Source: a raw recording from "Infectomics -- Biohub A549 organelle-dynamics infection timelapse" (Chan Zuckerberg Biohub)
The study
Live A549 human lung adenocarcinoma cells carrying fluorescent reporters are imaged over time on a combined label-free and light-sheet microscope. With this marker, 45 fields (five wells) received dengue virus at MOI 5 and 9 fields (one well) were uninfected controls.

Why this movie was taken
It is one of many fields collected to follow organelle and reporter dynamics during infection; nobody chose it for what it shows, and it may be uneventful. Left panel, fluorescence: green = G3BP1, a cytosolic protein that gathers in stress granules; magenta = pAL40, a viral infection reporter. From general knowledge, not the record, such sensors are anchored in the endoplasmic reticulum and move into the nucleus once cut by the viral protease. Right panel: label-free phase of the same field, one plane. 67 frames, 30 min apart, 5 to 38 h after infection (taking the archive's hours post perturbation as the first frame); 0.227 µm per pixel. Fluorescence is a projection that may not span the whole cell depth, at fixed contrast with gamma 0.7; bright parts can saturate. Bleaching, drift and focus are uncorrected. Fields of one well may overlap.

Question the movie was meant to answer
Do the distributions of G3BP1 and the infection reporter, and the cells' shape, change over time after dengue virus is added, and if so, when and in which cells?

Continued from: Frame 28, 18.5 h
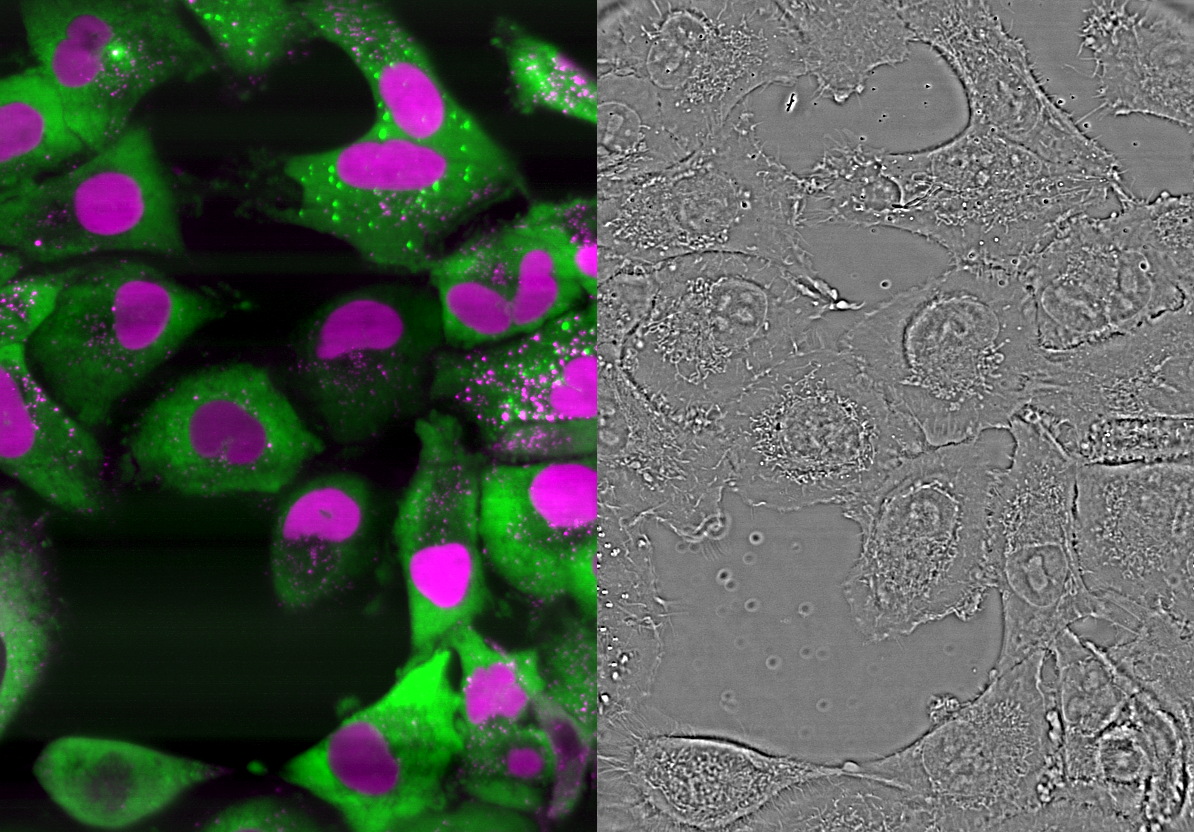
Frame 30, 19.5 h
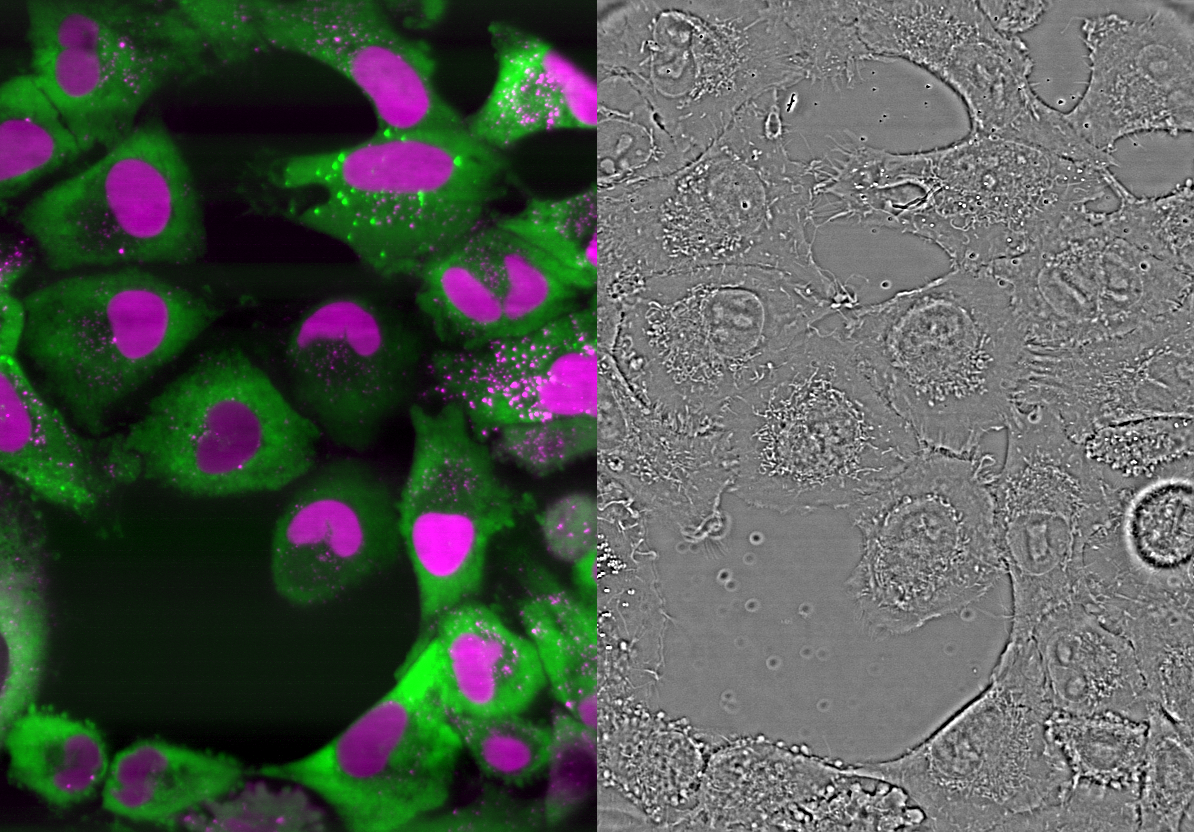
The lower-edge cell was dividing: it rounds into a compact sphere at 19 h with pAL40 and G3BP1 mixed, and by 19.5 h two daughters sit side by side, each with a pAL40-positive nucleus. This rules out the membrane rupture I considered. The daughters probably re-import already cleaved reporter, so their signal need not mean new protease activity. A bright-nucleus cell at the right edge then contracts, and at 19.5 h a rounded cell with mixed signal lies in its place, probably entering mitosis too, though detachment or death is possible.

Granules are receding in several cells. The upper-edge cell loses its foci and the cell joined to the spindle cell keeps few, while the spindle cell holds its own. The bright G3BP1 cluster beside the indented nucleus is gone by 19 h, which argues against a stable aggregate.

Both low-G3BP1 cells' nuclei bend into a C around pAL40 puncta, perhaps indented by perinuclear replication membranes, as in Zika-infected cells, or by the centrosome.

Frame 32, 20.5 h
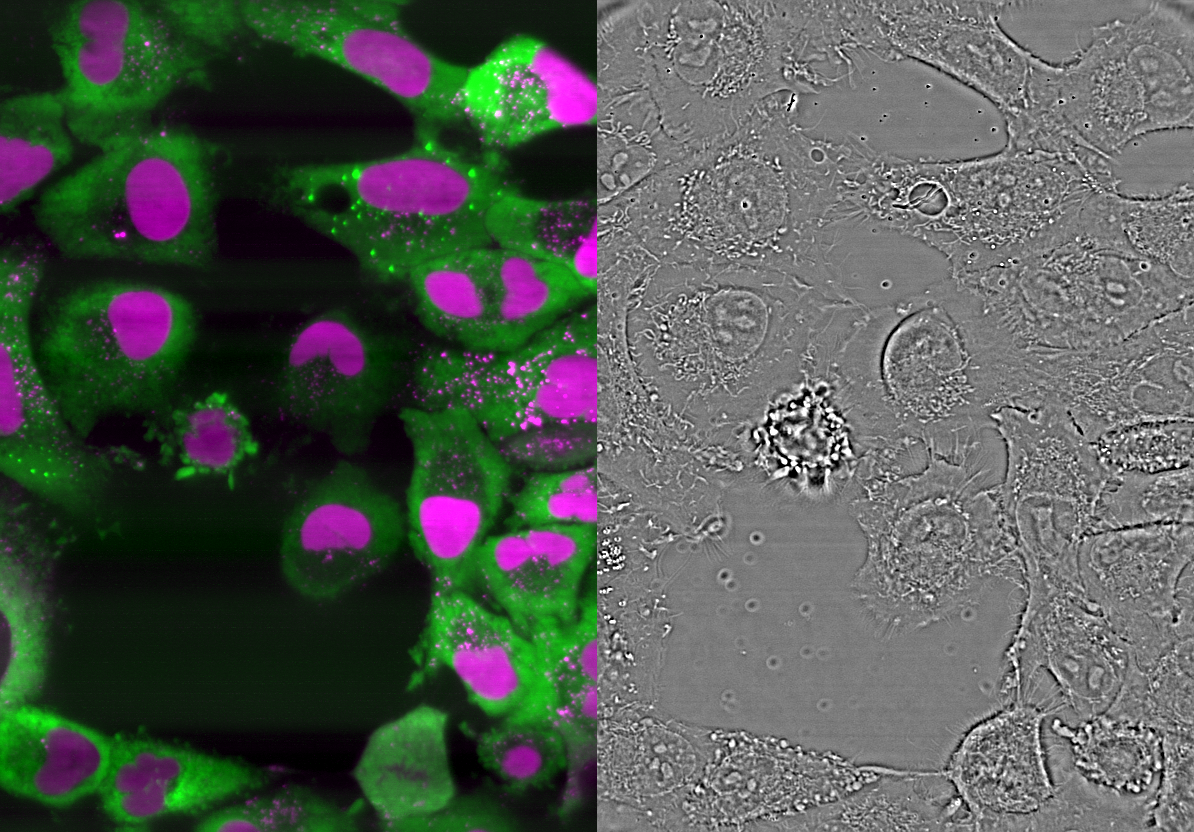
The indented-nucleus cell, the first to form stress granules and the first to clear them, collapses and probably dies within an hour. Spread and even in G3BP1 at 19.5 h, it retracts by 20 h with dozens of foci ringing its periphery, then becomes a small, heavily blebbed remnant with a shrunken nucleus. Apoptosis fits best: G3BP1 remains in the blebs and pAL40 in the nucleus, so gross lysis is unlikely. The foci could be a terminal stress-granule burst or cytoplasm condensing as the cell shrinks. Clearing the earlier granules therefore did not mean lasting recovery, and because its nuclear pAL40 was always weak while brighter neighbours survive, reporter level does not predict death here.

The rounded right-edge cell was dividing: two nuclei appear at 20 h amid mixed cytoplasmic signal and refill with pAL40 by 20.5 h, supporting rapid re-import. The high-G3BP1 cell bordering the gap then rounds, mixes both reporters and shows a dark central band, probably a metaphase plate. Infection has not stopped the cycle.

The spindle cell keeps its granules and rounds up a G3BP1-excluding vacuole, perhaps a macropinosome.

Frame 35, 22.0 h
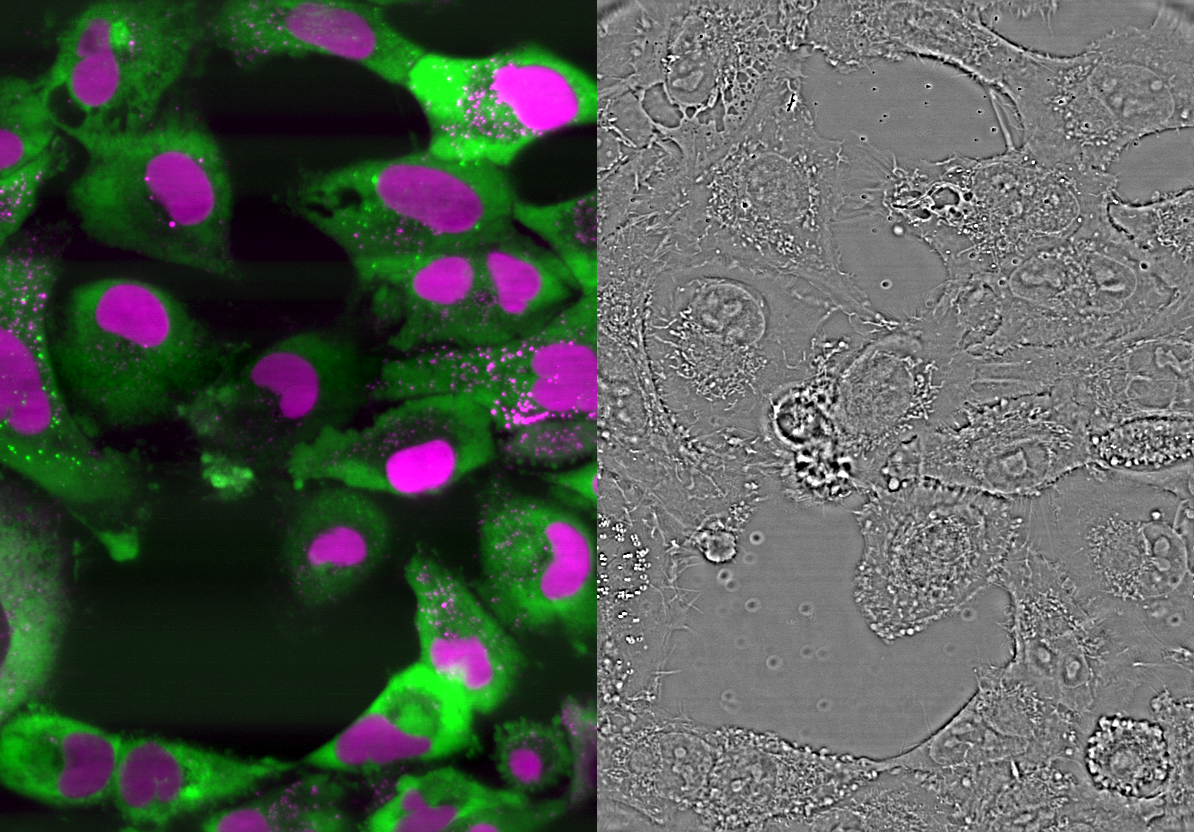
The high-G3BP1 cell at the gap completes mitosis, confirming its dark band as a metaphase plate. By 21 h one daughter has flattened along the gap with a weak pAL40-positive nucleus, and a probable sister lies below. The nucleus enlarges and brightens through 22 h beside a round G3BP1-poor zone. Because this zone forms so soon after division, reassembling Golgi or centrosome explains it at least as well as viral replication membranes; the C-shaped nuclei are thus weaker evidence for the latter.

The dying cell splits into two clumps by 21.5 h and loses nearly all pAL40 by 22 h, as expected if apoptosis proceeds to nuclear breakdown and leakage.

The spindle cell's G3BP1 granules thin out to a few small foci and its vacuole becomes an irregular cluster of pockets, so even its nine-hour stress response is partly reversible. Its nuclear pAL40 is also declining, while the binucleate cell beside it stays bright. The left-edge cell gains fine foci. The upper-left cell that held a G3BP1 cluster at 18.5 h develops large G3BP1-excluding vacuoles, perhaps macropinosomes, then shrinks them as a bright cluster reappears beside its nucleus, so its stress recurs.

The bright-nucleus central cell sends a ruffling front between the low-G3BP1 cells without forming granules.

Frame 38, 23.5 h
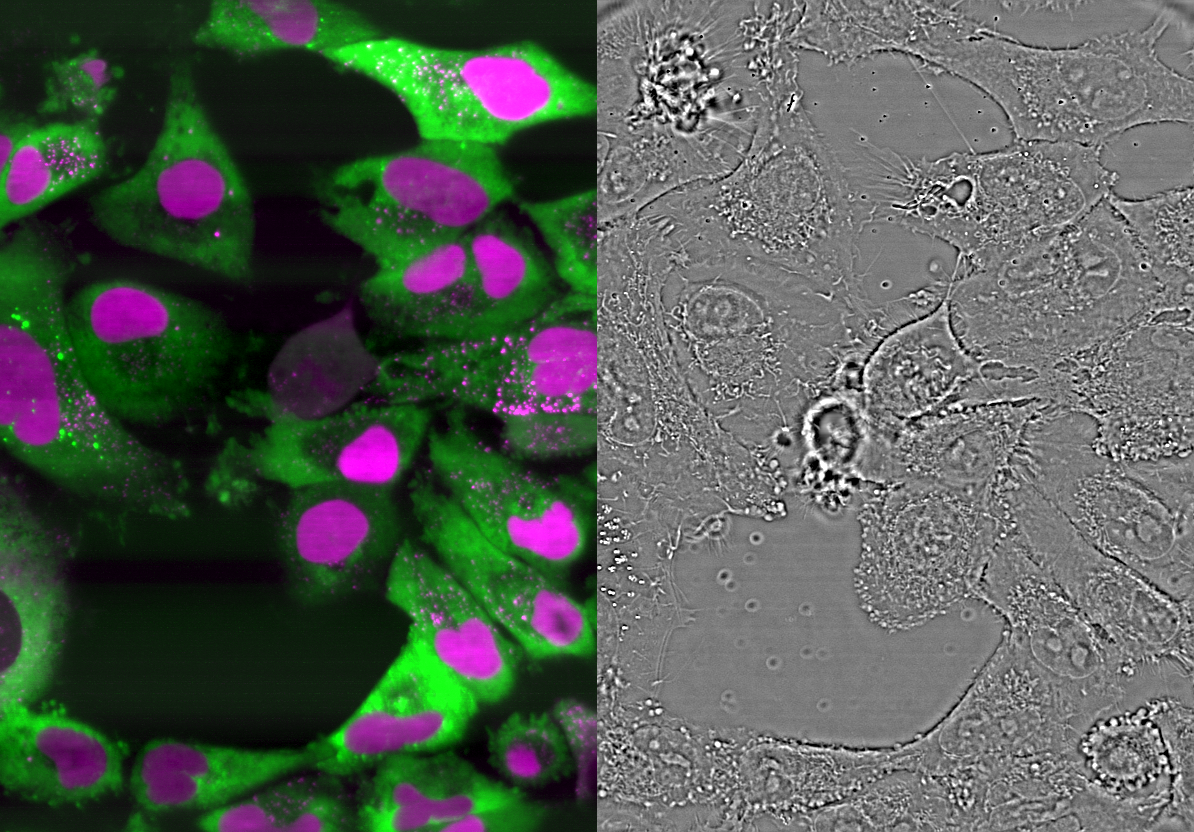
A second cell dies while another apparently enters mitosis, so neighbours with similar pAL40 histories still diverge. The vacuolated upper cell loses its bright G3BP1 cluster by 23 h, then collapses by 23.5 h into a blebbed remnant with a shrunken pAL40-positive nucleus. Apoptosis is again the best fit; the preceding vacuoles suggest membrane or osmotic stress but do not prove a viral cause.

The central low-G3BP1 cell still has a filled nucleus at 23 h, then contracts and spreads pAL40 throughout its cytoplasm by 23.5 h, leaving a darker irregular central patch, probably chromatin. Mitotic envelope breakdown fits best, though early death is possible until it divides.

That cell's nucleus and its lower partner's both lost their C shape by 22.5 h, and the partner's keeps enlarging, so the indentations were reversible rather than fixed by growing replication membranes. The left-edge cell's fine G3BP1 foci give way to fewer, larger granules, consistent with coalescence, so its stress continues.

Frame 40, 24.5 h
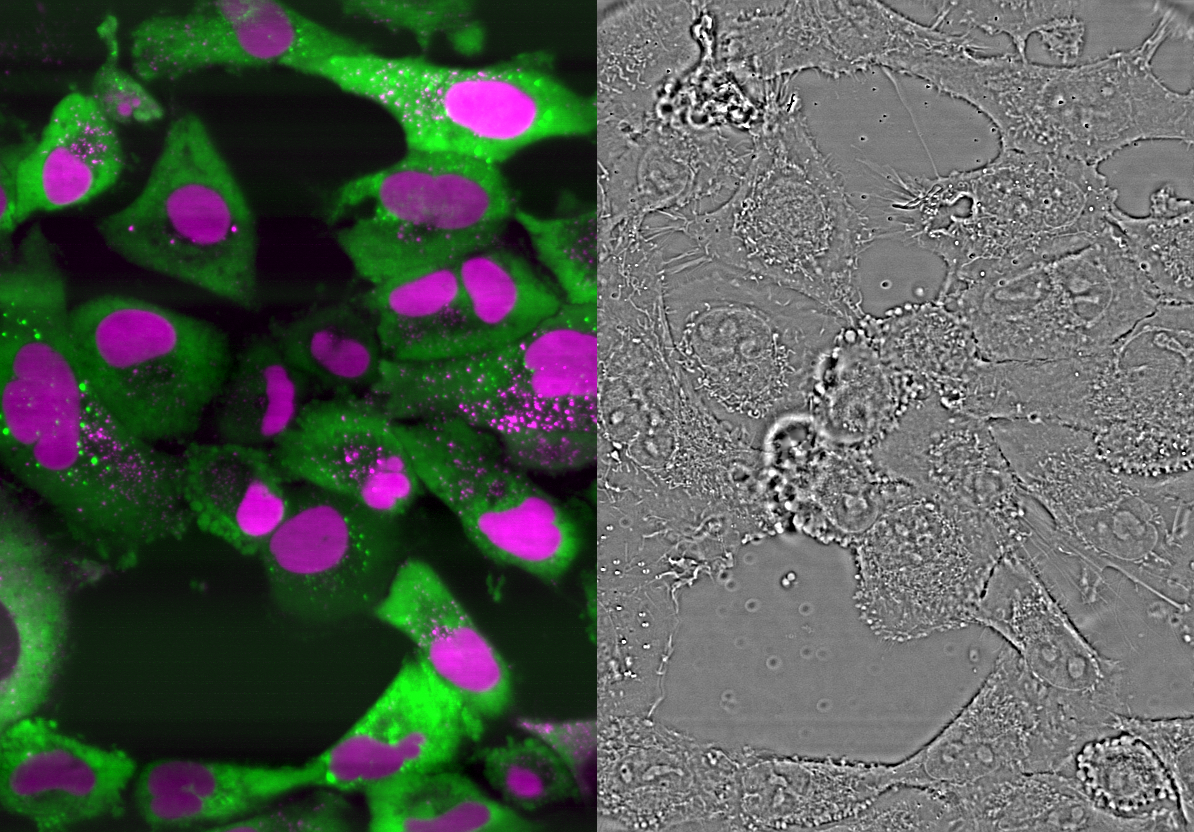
The central low-G3BP1 cell completes mitosis, which settles the choice I left open at 23.5 h in favour of division over early death. At 24 h two daughters hold mixed reporters around small chromatin-like bars, and by 24.5 h each has a pAL40-filled nucleus, again most simply explained by re-import of reporter already cleaved.

Its lower partner now gathers G3BP1 foci beside its enlarged nucleus, clearly by 24 h and persisting. Because this cell expresses little G3BP1, high expression is not required for condensation here, which strengthens a real stress-granule response.

A bright-nucleus cell from the right crawls more than a nuclear length per half hour into the space between daughters and partner, and its nucleus becomes lobed, probably squeezed by passage. The central bright-nucleus cell shifts away, compacting with a scalloped margin: retraction or early death are both possible.

The dying upper cell's nucleus breaks into dimming pieces, supporting apoptosis, while the left-edge cell keeps its granules.

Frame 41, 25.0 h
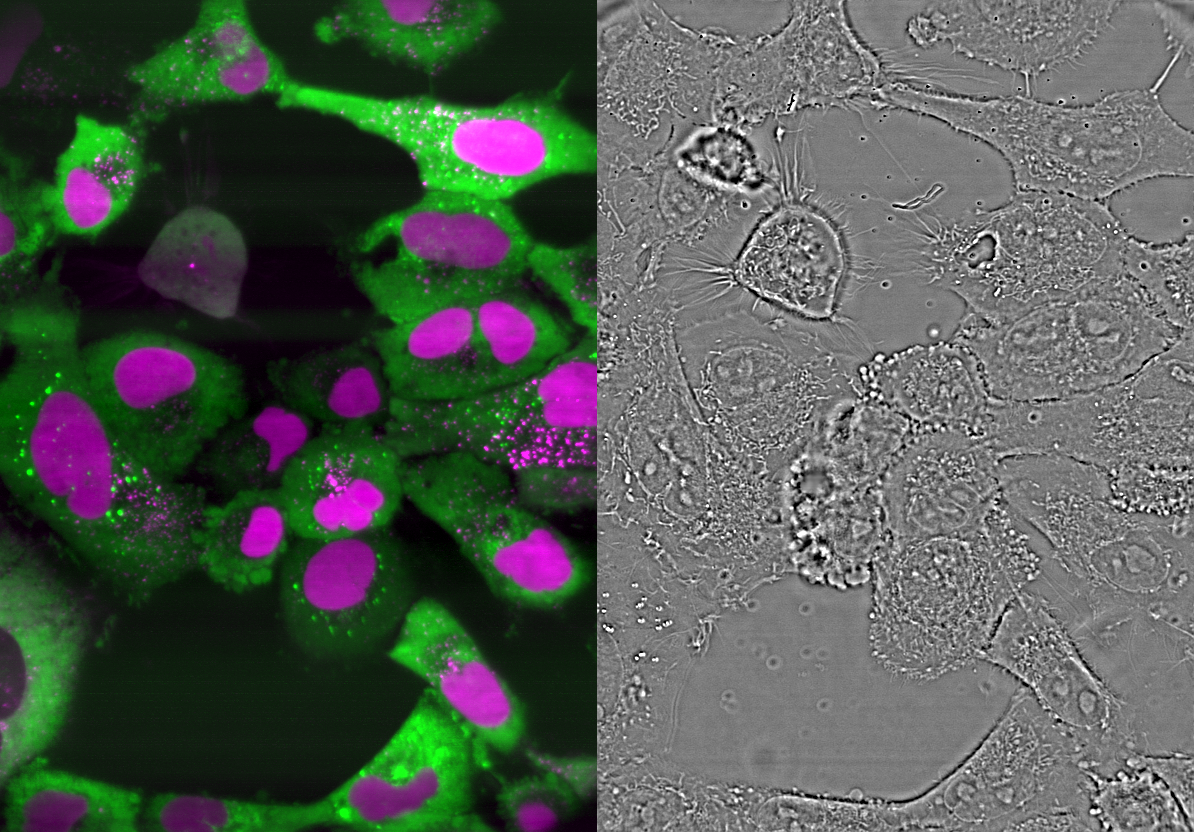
The spread cell bordering the upper gap is probably entering mitosis: its pAL40-filled nucleus is intact at 24.5 h, but by 25 h the cell has drawn in to a compact, refractile body. pAL40 and G3BP1 now mix through it around a faint, irregular G3BP1-poor patch, probably chromatin. Retraction fibres still tether it, and its smooth margin argues against the blebbing collapse seen in the two dying cells. Only separating daughters would confirm division.

The new low-G3BP1 daughters reshape their nuclei, one rounding and the other changing from a bar to a tailed wedge, as expected during early G1 expansion and respreading among crowded neighbours. The crawling bright-nucleus cell now carries a few G3BP1 foci beside its pAL40 puncta, while the lower partner and left-edge cell keep theirs, so stress granules persist.

The compact central cell retains its pAL40 nucleus, so death is not established. The dying upper cell remains as a refractile clump but loses nearly all reporter signal, consistent with late leakage, though it may have left the fluorescence volume.

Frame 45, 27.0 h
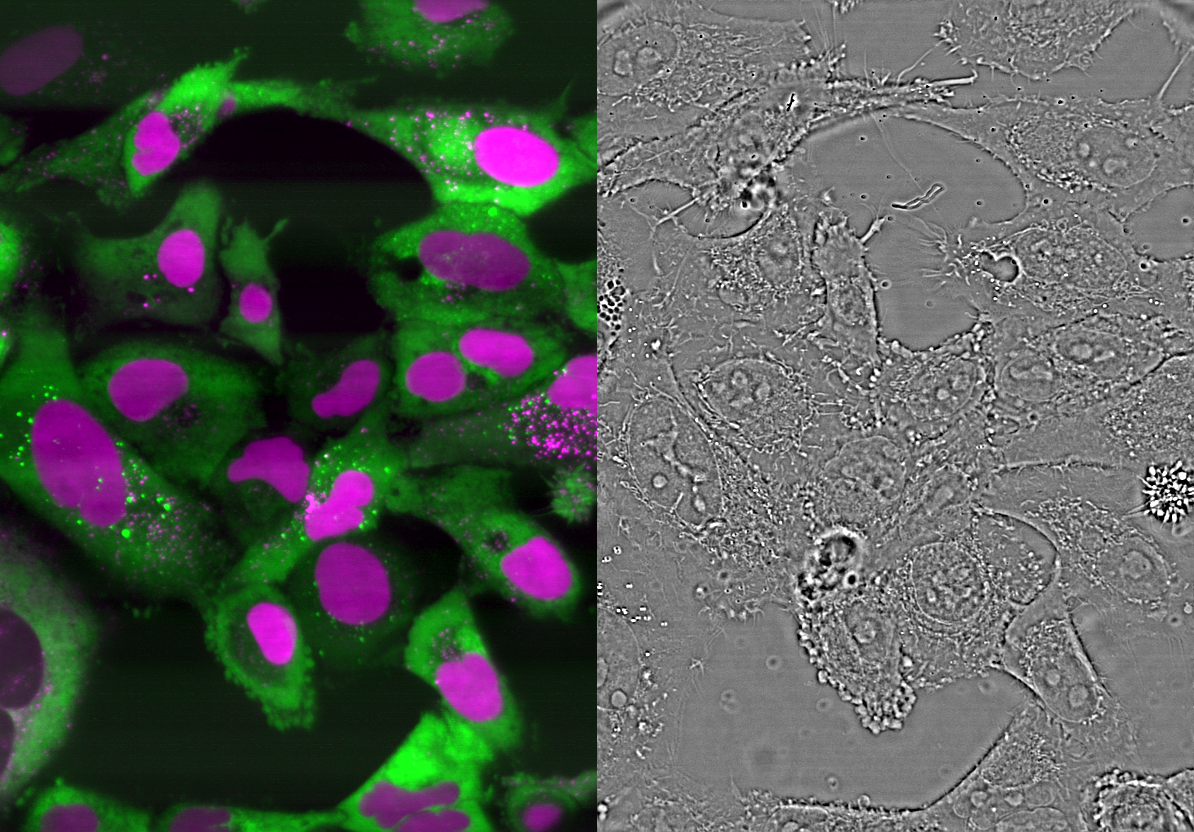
The rounded cell at the upper gap was dividing, not dying: it becomes a tethered sphere at 25.5 h and splits into two ragged, blebbing bodies at 26 h, and by 26.5 h two spread daughters have pAL40-filled nuclei. Blebbing is common as cells exit mitosis while the cortex contracts and relaxes, so blebs alone do not mark death. The cytoplasm loses its mixed signal as the nuclei fill, fitting re-import of existing reporter. The daughters differ in size, and pAL40 puncta are visible only in the larger, suggesting unequal inheritance.

A cell at the right edge does die: elongated and hazy with pAL40 at 26 h, it collapses by 26.5 h into a spiky, refractile body and stays so, the third death seen here.

The compact central cell respreads with a ruffled margin and an intact nucleus, so its contraction was reversible retraction rather than early death.

The lower partner's G3BP1 foci thin out and are few and faint by 27 h, another transient stress response. The left-edge cell keeps its foci and the crawling cell gains more, so stress remains unsynchronized. The first low-G3BP1 daughters' nuclei enlarge but stay irregular, probably shaped by crowding.

